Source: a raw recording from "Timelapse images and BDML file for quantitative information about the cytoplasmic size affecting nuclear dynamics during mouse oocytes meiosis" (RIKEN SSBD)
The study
The authors followed mouse oocytes with normal, experimentally halved or doubled cytoplasm through meiosis I by 3D confocal time-lapse, to test how cytoplasm size affects the acentrosomal spindle and chromosome alignment.

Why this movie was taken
It is one of several recordings of doubled-cytoplasm oocytes, collected for comparison with other cytoplasm sizes; it was not chosen for what it shows. Magenta: chromosomes (H2B-mCherry). Green: microtubule-organising centres, MTOCs (mNeonGreen-Cep192). Label names are inferred from companion recordings. The single panel is a 53 µm field around the chromosomes, smaller than the cell (0.133 µm per pixel in the source). Each of 78 frames is a maximum projection of 28 planes 1 µm apart, with fixed contrast, so depth is lost. The interval is not recorded (3 or 5 min in other recordings), nor is the time of nuclear envelope breakdown. Frames 39-66 are missing and shown black. The spindle is unlabelled and may be seen side-on, tilted or end-on. Stacks were apparently top-hat filtered and registered, so cytoplasm and overall drift are not shown; sudden dimming may be focus loss.

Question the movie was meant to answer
How do the MTOCs and chromosomes change in arrangement over time in an oocyte with doubled cytoplasm?

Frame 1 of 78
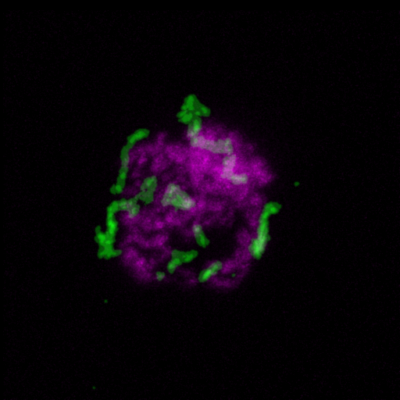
This is a mouse oocyte at the start of meiosis I, carrying extra cytoplasm around what looks like a single nucleus. Mouse oocytes have no centrioles. Their spindle grows instead from many MTOCs, clusters of pericentriolar proteins marked here by Cep192, and from microtubules nucleated near chromosomes by Ran-GTP. In other work on these oocytes, PLK1 loosens the MTOCs, dynein stretches them along the nuclear envelope, and after envelope breakdown KIF11 pulls them into fragments that are later sorted to two poles while the bivalents align between them. Doubling the cytoplasm changes the volume and the supply of maternal components relative to one chromosome set, which could alter how the MTOCs are sorted or how well the chromosomes align.

The oocyte is probably just before or around envelope breakdown. Its H2B-labelled chromatin fills a rounded territory about 21 µm across, roughly nuclear size, and is still too diffuse to resolve bivalents; a chromatin-poor area on one side may be the nucleolus. The MTOCs form long, bent ribbons that hug the rim or overlie the chromatin, as expected for material spread over a nuclear surface. They surround the chromatin on several sides, so no pole axis exists yet. The envelope itself is unlabelled, so its integrity is inferred.

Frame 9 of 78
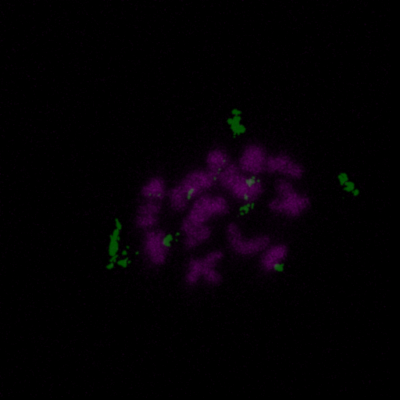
The oocyte has most likely passed envelope breakdown, and its chromosomes and MTOCs are now being driven apart. The chromatin first drew in from about 21 to 17 µm while condensing into lumps. It then opened again to roughly 23 µm along its longer dimension as separate bivalents emerged, including a cross-shaped one whose form fits homologues still joined by a chiasma. Outer MTOCs kept to the chromatin rim at first, then pulled clear as the chromosomes spread, reaching about 2-4 µm beyond them. That order places breakdown around frames 4-6, so frame 1 was probably before it.

The ribbons among the chromosomes had already broken into short pieces by frames 5-7. In other work KIF11, sliding newly grown microtubules, drives this fragmentation after envelope breakdown (PMC4501430), and it probably pushes the MTOCs outward here too. Three outer clusters and several inner fragments remain, so two poles are not yet sorted. Both labels have faded steadily since the first frame, so the smaller MTOC area and the beaded look of the outer ribbons need not mean Cep192 loss or further breakage.

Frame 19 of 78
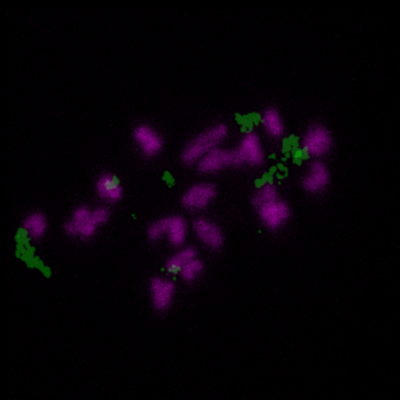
The oocyte is pulling its MTOCs and bivalents along one long axis but is not gathering the chromosomes at its middle. The outermost MTOCs on opposite sides moved from about 31 µm apart to 40 µm by frames 14-16, consistent with KIF11-driven spindle elongation, though the spindle is unseen. The chromosome spread kept widening, from 23 to about 42 µm, so the bivalents are strung from one MTOC group to the other. In other work, bivalents of normal mouse oocytes gather centrally as the spindle elongates, and pole-to-pole scatter appeared when HSET was overexpressed (PMC5797964). At one end a bivalent travels outward beside a lone MTOC ribbon, probably held by that pole's microtubules.

At the other end the sorting changed direction. From frame 16 the outlying cluster moved inward, and by frame 19 it lay close to two others, as expected if dynein or HSET is clustering minus ends. Two bivalents now lie beyond this group, so it is not yet a clean pole, unless depth misleads. Smaller MTOCs remain among the chromosomes. Both labels faded to a low around frames 12-13 and then rose together, and the lone ribbon, beaded when dim, is continuous again by frame 18, so the dimming reflects imaging rather than Cep192 loss.

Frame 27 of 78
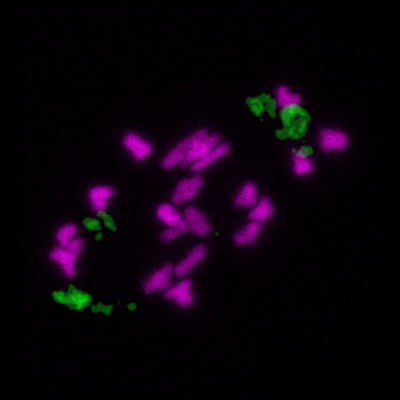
The oocyte is completing a crude bipolar sorting of its MTOCs, but its chromosomes are not yet aligned. By about frame 22 the scattered clusters at one end had merged into a dense mass, which has since partly split in two. At the other end the ribbon shortened into a compact pole with a trail of fragments leading to it. Several inner MTOCs converged into one group about 10 µm from that pole, still abutting a bivalent. This suits minus-end clustering, probably by dynein and HSET. The outer MTOC span dipped from about 41 to 38 µm around frame 24 and returned to 42 µm, while its axis turned about 15-20° in projection, so there is no net elongation during sorting.

Several central bivalents lie stretched parallel to this axis, suggesting opposing kinetochore pulls, and one moved about 5 µm inward to join another there. Three remain around the denser pole, at least one beyond it, and others crowd near the opposite pole. Congression therefore lags behind pole sorting; from this oocyte alone, that cannot be blamed on extra cytoplasm.

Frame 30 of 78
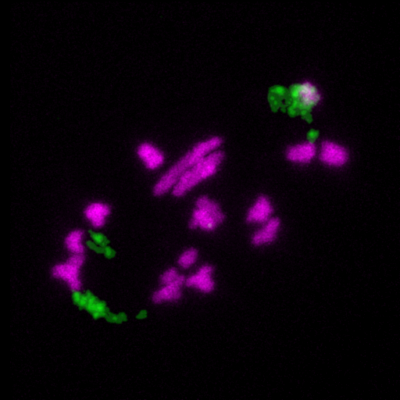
The oocyte keeps consolidating its poles, while most bivalents hold their positions. At the denser end the two MTOC masses closed up by frame 29, so the earlier split did not last; a small satellite still lags nearby. At the opposite end the inner MTOC group and the outer ribbon drew closer, from about 10 to 8 µm apart. Minus-end clustering by dynein and HSET would explain both. The outer MTOC span stays at about 41-43 µm, so no clear further elongation is evident.

The central bivalents lie more nearly parallel to this axis, and one moved up against the elongated pair. This fits tension from opposite poles, although overlap in projection could lengthen the rods. The bivalents near both poles have not congressed: one now overlies the denser MTOC mass, and two sit side by side next to it. They probably lack stable attachment to the opposite pole. A faint Cep192 speck over the central cluster may be an unsorted MTOC fragment.

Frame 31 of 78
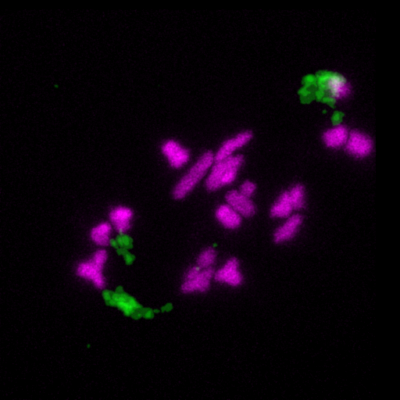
The oocyte's central bivalents are rearranging while its two MTOC poles hold. The chromosome-MTOC assembly shifts together by about 3.5 µm, which is registration or drift rather than spindle migration. Taking that out, the outer MTOC span is still about 43-44 µm, and the inner MTOC group sits only marginally closer to its outer ribbon.

The longest central rod, at least 10 µm long, now resolves into two shorter ones end to end, and the bulky central cluster into two or three bodies. The long rod was therefore probably two bivalents overlapping in projection, which weakens my earlier reading of its length as kinetochore tension. Early homologue separation would look similar, but is less likely with several bivalents still near the poles.

Those polar bivalents have not congressed. Cep192 specks beside and over another chromosome group may be unsorted MTOC fragments; the earlier speck on the central cluster is no longer there, so it may have moved.

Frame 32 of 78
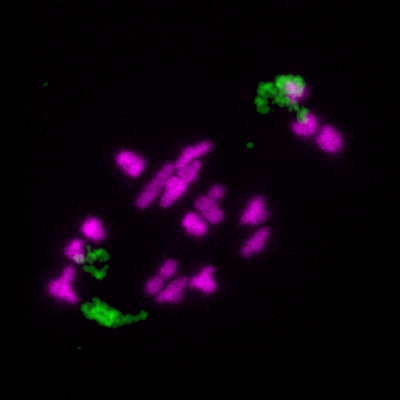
The oocyte's chromosomes and MTOCs are turning together as one body. Besides another shared shift, the assembly rotates about 3-5° in projection, with both poles and nearly all the bivalents taking part. Simple drift would not rotate it, so the unseen spindle probably links these parts mechanically, although turning of the whole oocyte would look the same. The outer MTOC span, about 43 µm, does not clearly change.

Within this frame of reference, the MTOCs gather strays: the lagging satellite now connects to the denser pole, and the ribbon's detached tail rejoins it. Meanwhile the inner group opens into two arcs and the dense mass loosens, so the poles are still remodelling, probably through competing clustering and sliding forces.

The bivalents do not congress. The lower group resolves into three bodies and the central ones remain parallel to the axis, while about three still sit near each pole. Isolated Cep192 specks cannot be tracked between these frames, so the fragment interpretation remains tentative.

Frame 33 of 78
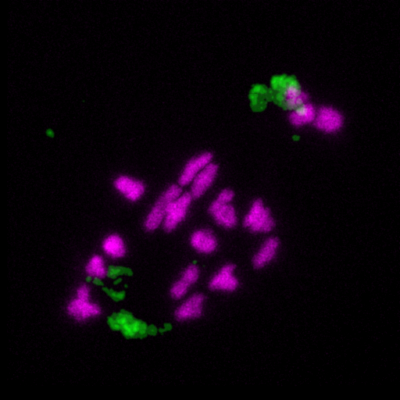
The oocyte is still remodelling its poles without bringing its chromosomes to the middle. MTOCs and most chromosomes turn together by roughly another 6-8° in projection, and the outer MTOC span, about 42 µm, changes by only 1-2 µm, within what tilt could produce.

Clustering and dispersal continue side by side. The inner MTOC group breaks into several pieces but lies slightly closer to the outer ribbon. The ribbon's main body shortens while its tail beads into fragments, so the tail's reattachment was brief. The denser pole becomes two lobes joined by a thin bridge. Opposing dynein/HSET and KIF11 forces could produce this.

Beside that pole, two bivalents move about 1-2 µm closer to the MTOCs and away from the central chromosomes. This is the opposite of congression and suggests one-sided attachment, although tilt could contribute. The central cluster now resolves into four axial rods. About 18 bodies are visible in all, close to a mouse oocyte's 20 bivalents, which supports overlap rather than homologue separation.

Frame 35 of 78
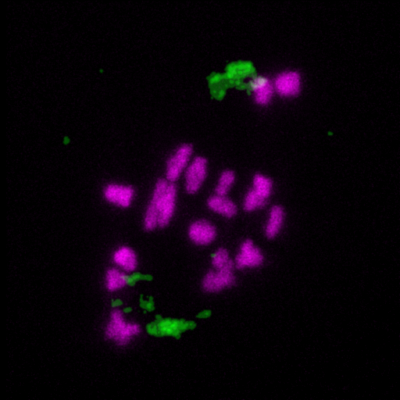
The oocyte's chromosomes and MTOCs keep turning together, now by about 15-18° over two frames, faster than before. Most bivalents and both poles share the turn, supporting a mechanical link through the unseen spindle. Two isolated Cep192 specks did not follow it, if they are the same specks throughout. That tentatively favours the spindle turning within the cytoplasm over rotation of the whole oocyte.

The outer MTOC span falls from about 42 to 39 µm. At the less dense pole, ribbon and nearby bivalents draw closer to the central chromosomes together, so tilt or slight spindle shortening explains this better than congression. Two bivalents on the other side of that half now overlap, while a compound body near the middle opens into two rods, also compatible with a changing view.

Pole remodelling continues: the denser pole's lobes rejoin broadly, but the inner MTOC fragments remain scattered. One stays beside a bivalent, and the ribbon's tail has detached again. Bivalents still sit at both poles, so alignment remains incomplete.

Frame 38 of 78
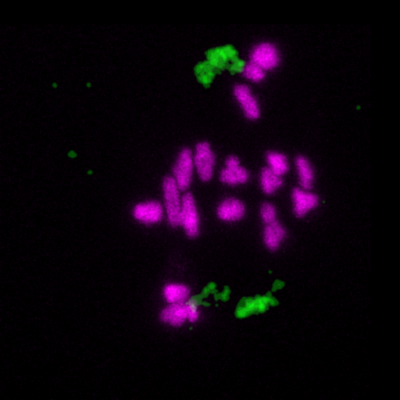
The oocyte shows its clearest sign of congression so far, though only in some bivalents. Between frames 37 and 38, a rod separates from the pair beside the denser pole and lies about 3 µm nearer the central chromosomes, its long axis along the spindle. Its neighbour hardly shifts, so tilt alone is unlikely; microtubules from the opposite pole, or kinetochore motors such as CENP-E, may be pulling it. A third bivalent, hidden before, now shows beside that pole, so two remain stranded there. The compound body on the other side also draws about 2.5 µm toward mid-spindle, tightening the central band from about 18 to 15 µm.

At the less dense pole, three bivalents instead bunch together off-axis, while inner MTOC fragments reconnect into a chain touching them. This fits minus-end clustering with one-sided attachment.

The assembly turns another 22°, and the outer span falls to about 36-37 µm, with pole centres 32 µm apart. Isolated Cep192 specks changed in number and position, weakening my earlier argument for spindle turning within the cytoplasm. Some 19-20 bodies now resolve, consistent with intact bivalents.

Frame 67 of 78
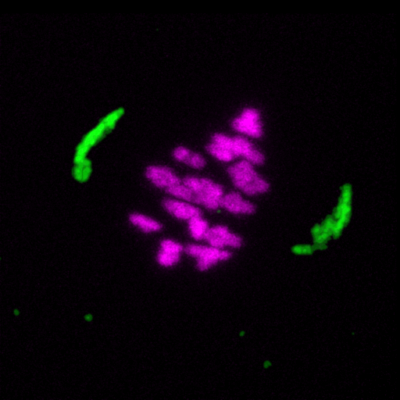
The oocyte has now brought its lagging bivalents toward mid-spindle and tidied its MTOCs into two facing poles. The 28 missing frames hide which came first. No chromosomes remain beside either pole: their spread along the axis has fallen from about 37 to 17 µm and is centred between the poles, whose separation is little changed at about 33-34 µm. Most rods lie along the axis, so the stranded bivalents have probably gained attachments to both poles and come under balanced tension.

Each MTOC set has become an arc about 11 µm long, curved around the spindle end, and the inner chain no longer stands apart. This fits minus-end clustering into broad poles, as on the barrel-shaped spindles described in mouse oocytes, although one arc keeps a loose inner spur.

Alignment remains imperfect. The bivalents are staggered rather than in a tight plate, and one sits out toward a pole. No two separating sets are visible, so anaphase has not begun.

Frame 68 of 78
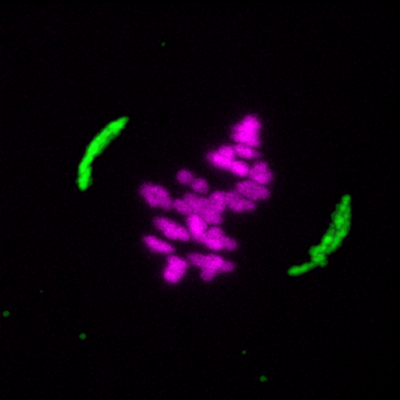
The oocyte is still adjusting individual bivalents within an otherwise stable bipolar spindle. After allowing for a shared shift, the bivalent that sat out toward one pole has moved about 1.5-2 µm inward and now lies level with its neighbours. Two other rods on the same side edged outward by about 1 µm, so the axial spread stays near 16-17 µm. Opposite movements side by side cannot come from simple drift and suggest separate kinetochore pulls, although small tilts could contribute.

One bivalent now appears as two lobes with a narrow waist, still about 2 µm apart. This fits homologues held by a chiasma under tension. The cluster on the far side opens into more bodies, probably because overlap has eased.

The MTOC arcs are smoothing: one loses its swollen end, and the other's inner spur folds closer to its arc. Their separation stays near 33 µm and no two chromosome sets are parting, so anaphase has not visibly begun.

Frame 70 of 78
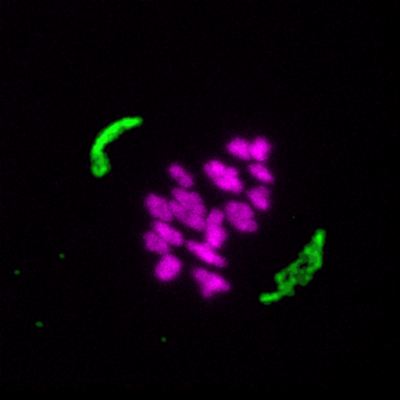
The oocyte keeps its bivalents gathered at mid-spindle while the whole assembly turns. Between frames 69 and 70 the pole axis swings about 12° and the bivalents reorient with it, as expected if microtubules tie them together. The distant Cep192 specks also shift in a broadly similar sense, so turning of the whole oocyte remains possible. The projected pole separation falls from about 33 to 30-31 µm, while the chromosomes' axial spread stays near 16 µm. Tilt could produce this without true spindle shortening.

One MTOC arc opens into a mesh with gaps, and the other's swollen end is back, so the earlier smoothing did not last. Each pole may be a perforated cap now seen more obliquely, though loosening of Cep192 material would look similar.

The bivalents now resolve more clearly, most still lying along the axis. The two-lobed one has closed its waist, suggesting fluctuating tension or a changed view rather than homologue separation. No two sets are parting, so anaphase has not visibly begun.

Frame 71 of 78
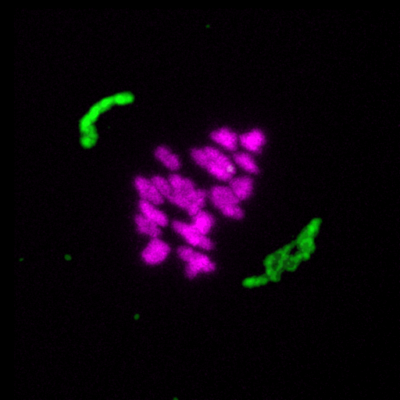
The oocyte is holding its bivalents between two stable poles while neighbouring bivalents make small adjustments. Allowing for a shared shift of about 3 µm, the pole axis turns only 3-4°, far less than the previous swing. The poles stay about 31 µm apart, and the chromosomes' axial spread remains about 15-16 µm.

In the central cluster, one rod has slid roughly 1 µm toward a pole, and the upright body beside it now resolves into two parts. The two adjoining lobes at the outer edge also open a gap, their centres going from about 2.7 to 3.7 µm apart. Only this local pair parts, and not squarely along the axis, so two neighbouring bivalents losing overlap is likelier than homologue separation. No general anaphase is visible.

The perforated mesh persists at one pole, with sharper gaps, so it is probably real MTOC structure rather than a momentary view. A Cep192 speck now overlies one bivalent; it could be a stray MTOC at another depth.

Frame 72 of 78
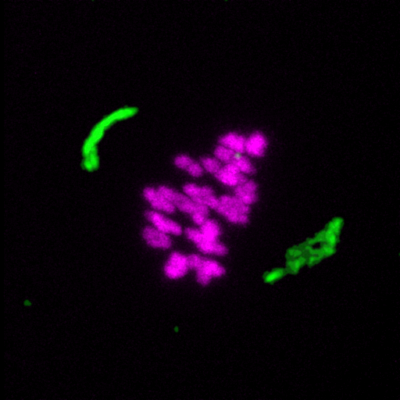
The oocyte is still adjusting individual bivalents between two stable poles. The pole axis turns back by about 8°, reversing the previous swing, and most bivalents turn with it; the poles stay about 31 µm apart and the axial chromosome spread is about 14-15 µm. Two Cep192 specks far from the spindle move more as if they shared this turn than as if they stayed behind, so the whole oocyte may be rotating.

Allowing for that shared motion, one outlying bivalent has moved about 1.5-2 µm inward, closing the gap to its neighbour, and now shows a narrow waist. It is probably adjusting under opposing kinetochore pulls, with its homologues still held by a chiasma.

The outer-edge pair that parted last time has drawn back from 3.7 to about 3.2 µm apart, which supports neighbouring bivalents over homologue separation. Next to it, the broad body resolves into more parts, probably through reduced overlap. No general anaphase is visible.

The perforated pole persists. The Cep192 speck now lies over a gap between bivalents, so if it is the same speck, it is not firmly bound to the one it overlay.

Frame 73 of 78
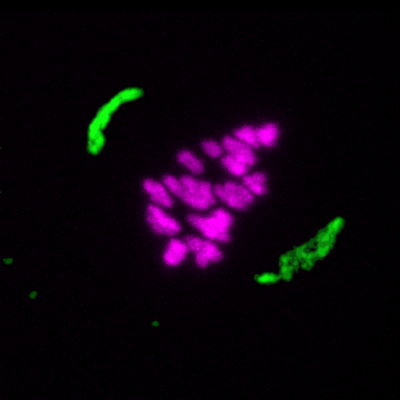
The oocyte is keeping its bivalents at mid-spindle under what looks like continuing small kinetochore adjustments. The poles and most chromosomes turn back together by 3-6°, undoing much of the previous turn, while pole separation stays near 31-32 µm and axial chromosome spread near 14-15 µm, so neither elongation nor further congression is evident.

The bivalent that had moved inward loses its waist, as happened in another rod earlier, suggesting fluctuating tension or a changed view. Its neighbour lies about 1 µm nearer the same pole relative to it. On the opposite side, one body separates from a cluster and edges about 1 µm toward its pole. The outer-edge pair closes further, from 3.2 to about 2.8 µm, again favouring neighbouring bivalents over separating homologues. No two sets are parting.

The perforated pole narrows and its largest gap closes, leaving a granular mesh, through either Cep192 compaction or tilt. The speck over the chromosomes is no longer visible, so its link to them remains unproven.

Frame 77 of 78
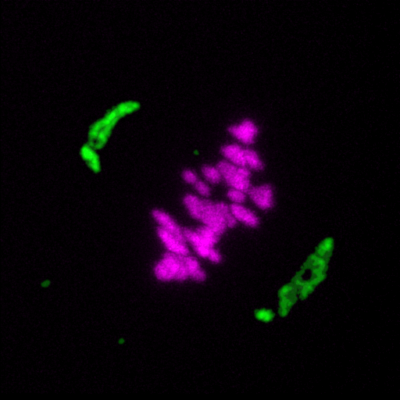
The oocyte is compacting its bivalents into a narrower, still irregular band at mid-spindle. Axial chromosome spread falls from about 14-15 to 12-13 µm while the pole centres move slightly apart, from about 32 to 33-34 µm, so further congression is more likely than spindle shortening or tilt alone. The perforated pole turns about 12° and now faces more squarely across the pole axis; the band, already nearly square to that axis, turns about 6° and stays so.

One rod on the band's poleward side has resolved into two lobes along the spindle, about 2 µm apart, for four frames. This fits homologues under kinetochore tension, although two small bivalents could look alike. The outer-edge pair overlapped and then turned, again unlike separating homologues. No general anaphase is visible.

MTOC remodelling continues: perforations appear in the smoother arc as its end splits off, and the opposite pole regains a large hole while its end fragment detaches. A Cep192 speck, if the same one, crosses several bivalents and leaves the band, indicating no lasting attachment to one chromosome.

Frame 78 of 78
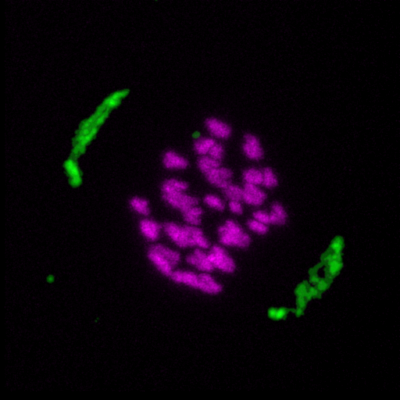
The oocyte has most likely entered anaphase I, with homologues starting to part toward opposite poles. In one interval the compact chromosome band opens from about 12 to 18-19 µm along the pole axis, while its width across the axis, about 22-24 µm, does not grow. The bivalents give way to smaller, dispersed bodies, roughly 28-30 of which resolve, more than 20 intact bivalents would allow. The poles also move apart, from about 33 to 36 µm. Tilt could hardly widen the band while lengthening the pole axis.

Probably APC/C has activated separase, which cuts arm cohesin and releases the chiasmata. Kinetochore microtubules then pull the homologues apart while the spindle elongates. Two clean sets have not formed, and this is the last frame, so segregation accuracy is unknown.

The bivalents were still staggered just before, so separation apparently began without a tight plate; normal-sized oocytes are needed to link that to extra cytoplasm. Both poles persist, one straightening and lengthening, the other rejoining its end fragment by a thin bridge.

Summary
A mouse oocyte without centrioles builds its meiosis I spindle by sorting many MTOCs into two poles, while microtubules and kinetochores move bivalents between them. This doubled-cytoplasm oocyte probably broke down its nuclear envelope around frames 4-6. MTOC ribbons among the chromosomes fragmented and the outer ones moved apart, reaching about 40 µm by frames 14-16, and the chromosomes dispersed with them. Both labels faded until frames 12-13 and then recovered; another doubled oocyte dims at the same frames, so this is imaging, not Cep192 loss. By frames 22-27 the MTOCs had gathered into crude poles, but several bivalents stayed beside or beyond them. Between frames 30 and 38 the assembly turned by about 50°, the projected distance between pole centres fell from about 38 to 32 µm, and one or two chromosome bodies began to congress. During the missing frames 39-66 the rest reached mid-spindle and the MTOCs formed two opposed arcs. Bivalents kept adjusting through frame 77, then the band abruptly opened at frame 78, probably at anaphase I onset. If the interval was 3 or 5 min throughout, breakdown to frame 78 took roughly 3.7 or 6.1 h. KIF11, dynein, HSET and separase are inferred from other work.

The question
The movie answers this partly. MTOCs went from perinuclear ribbons (frame 1) to scattered clusters (frames 9-19), uneven crude poles (frames 22-38) and opposed arcs (frames 67-78). Chromosomes went from a compact nuclear territory to dispersal over as much as 45 µm (frame 33). Pole sorting preceded alignment: bivalents still lay near both poles at frame 38, with an axial spread of about 37 µm. This fell to about 16-17 µm by frame 67 and 12-13 µm by frame 77. The missing frames hide most of the congression and the final pole assembly, and projection limits the distances. In companion recordings, chromosomes dispersed over at most about 34-37 µm in three other doubled oocytes and about 30 µm in one sparsely sampled electrofusion control. That fits wider dispersal with more cytoplasm, but this oocyte is the extreme case and a single control cannot establish the cause.

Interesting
1. The oocyte apparently began anaphase from a staggered band (frames 77-78), about 12 µm deep, against about 9 µm in another doubled oocyte just before its clear anaphase. The spindle checkpoint may tolerate imperfect alignment. Meiosis I in oocytes is reported to proceed despite rare misaligned bivalents (PMC3898714), so dilution of the signal in more cytoplasm is possible but not required. Confidence is moderate to high for anaphase, and low for dilution. Imaging MAD1 or MAD2, securin and kinetochores through anaphase, and counting chromosomes afterwards, would test it in all three cell sizes.

2. One pole became a perforated mesh while the other stayed smoother until a small hole appeared at frame 77 (frames 70-78). Cep192 may form a flexible net whose openness reflects the balance of clustering and sliding forces. The electrofusion control also shows ring-like poles, so openness is probably not special to extra cytoplasm. I am fairly confident of the holes, since they persist and recur, but less so of a lasting pole difference, because tilt matters. Three-dimensional super-resolution imaging, with HSET or KIF11 inhibited, would test this.

3. Poles and bivalents turned together (frames 31-38 and 69-77). This suggests mechanical coupling, but whole-oocyte rotation remains possible: distant Cep192 specks seemed to stay behind at frames 34-35, yet tended to share the turn at frames 69-72. Confidence is high for shared turning, low for its cause. Tracking cortical landmarks with labelled microtubules, with and without actin disruption, would separate the two.

